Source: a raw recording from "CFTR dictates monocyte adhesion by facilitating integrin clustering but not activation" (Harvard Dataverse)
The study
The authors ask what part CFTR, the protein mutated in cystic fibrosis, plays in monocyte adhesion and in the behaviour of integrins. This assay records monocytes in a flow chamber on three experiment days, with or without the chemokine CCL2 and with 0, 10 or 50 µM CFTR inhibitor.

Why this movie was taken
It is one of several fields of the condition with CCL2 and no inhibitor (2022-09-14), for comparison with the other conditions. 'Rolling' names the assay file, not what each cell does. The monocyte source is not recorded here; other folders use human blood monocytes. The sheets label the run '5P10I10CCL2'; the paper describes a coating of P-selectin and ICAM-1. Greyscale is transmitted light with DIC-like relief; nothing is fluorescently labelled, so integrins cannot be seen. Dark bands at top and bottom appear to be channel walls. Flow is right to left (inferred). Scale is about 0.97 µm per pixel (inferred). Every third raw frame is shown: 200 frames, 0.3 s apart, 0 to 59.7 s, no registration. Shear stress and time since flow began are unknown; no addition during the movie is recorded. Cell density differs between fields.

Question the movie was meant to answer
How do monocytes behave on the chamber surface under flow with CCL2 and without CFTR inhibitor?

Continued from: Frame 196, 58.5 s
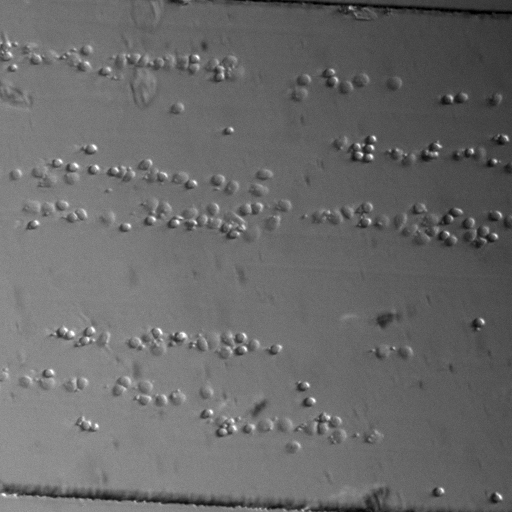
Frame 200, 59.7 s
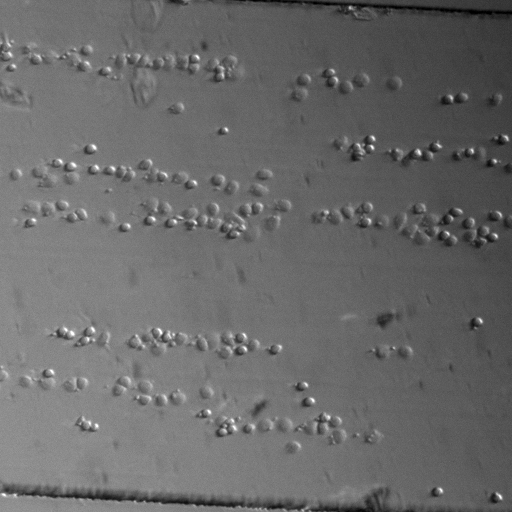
Monocytes end the recording still rolling, with slips concentrated inside the strings. In the upper central string, the lower upstream sphere of a compact six-cell cluster barely moves until 59.1 s, then slides roughly 8–10 µm and partly overlaps its neighbour. In the next group upstream, another sphere moves about 13 µm onto a broad cell. Failure of a few weak P-selectin or cell–cell bonds explains both moves, and contact with the next cell may brake them. In the lower half, the sphere that had reached a broad cell rolls off it at about 11 µm/s, leaving the broad cell in place, so that contact again failed to anchor it.

Isolated rollers average up to about 5 µm/s, and the cell that had paused for some 24 s rolls on at about 2 µm/s. Broad cells and the lone sphere, now visibly flatter, have held for nearly 60 s, probably through β2 integrins. With CCL2 and no CFTR inhibitor, this field therefore shows stable, maturing adhesion beside reversible rolling. One cell captured at about 30 s remains between held neighbours, but none crossing bare floor stayed stopped. Neutrophils on P-selectin, ICAM-1 and a chemokine are reported to pass from rolling to arrest within 30 s (PMC9692129), so most lasting arrests here probably happened before recording.

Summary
P-selectin–PSGL-1 bonds are expected to let monocytes roll, and CCL2 to activate β2 integrins that grip ICAM-1; none of these molecules is visible here. Two states were present from 0.0 s: rolling spheres, and held cells, both round and broad. At any time about three quarters of the detected cells were held, and most broad cells kept their places for 59.7 s.

Rollers mostly averaged 1–10 µm/s, with surges to nearly 30 µm/s as bonds probably failed and re-formed. Strings gained cells (about 5, 18.9, 20 and 30 s) and exchanged them as loose spheres slipped and braked against neighbours (9–18, 26–28 and 43–45 s). Longer holds also failed: one cell probably left a cluster after about 17 s (40.2 s), and one roller, almost motionless on floor near held cells from about 33 to 57 s, moved off again. Rolling looked slower after 46 s because the fastest cells had left; rollers present throughout showed no shared slowing.

Several held round cells became broader and flatter, suggesting spreading. The lone sphere lost about 30% of its relief, half of it after 45 s, while fixed marks stayed equally sharp.

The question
The movie answers it partly. With CCL2 and uninhibited CFTR, stable adhesion and reversible rolling coexist. Broad cells and a lone sphere hold in every frame. A lower-half pair, however, each travels about 110 µm at just under 2 µm/s without stopping for good, and a roller near the lower wall speeds up from about 0.5 to 1.5 µm/s while its neighbour stays. Stops beside held cells were often temporary.

One cell captured at about 30 s stayed between held neighbours to the end, creeping about 0.2 µm/s; no roller on bare floor arrested for good. Most holding began before recording. Matched fields from the same day do point to CCL2: without it, in two fields, only 2–3% of cells held for 10 s, against about 65–75% in this and one other CCL2 field, although median rolling speed was similar (about 2 µm/s). One CCL2 field with 10 µM CFTR inhibitor still held roughly half its cells. Densities differ, so CFTR's part cannot be assigned without more inhibitor fields.

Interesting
1. Held spheres flatten within the minute, at different times. One near the upper wall flattens between about 8 and 22 s, one at the downstream end of the inlet-side string after about 29 s, and the lone sphere mainly after 45 s. Unchanged neighbours and debris argue against a focus shift. This could be integrin-dependent spreading. Confidence is high that the cells flatten, moderate that integrins drive it. Interference-reflection imaging with β2 blockade, with and without CFTR inhibitor, would test it.

2. Monocytes gather in strings along the flow, and newcomers brake there. The other CCL2 field examined has such strings; the two fields without CCL2 have rolling clumps instead. Held cells may capture others through PSGL-1 and L-selectin, but streaky coating or flow shelter could do the same. Confidence is high for the pattern, low for the cause. L-selectin blockade, labelled coating and bead controls would separate these.

3. Small particles sit beside several cells; one at the lone sphere lies on its downstream side and shifts over time. They could be platelets, which carry P-selectin and might bridge monocytes, or membrane fragments, tethers or debris. Confidence is low. CD41 and membrane staining, then platelet depletion, would test this.

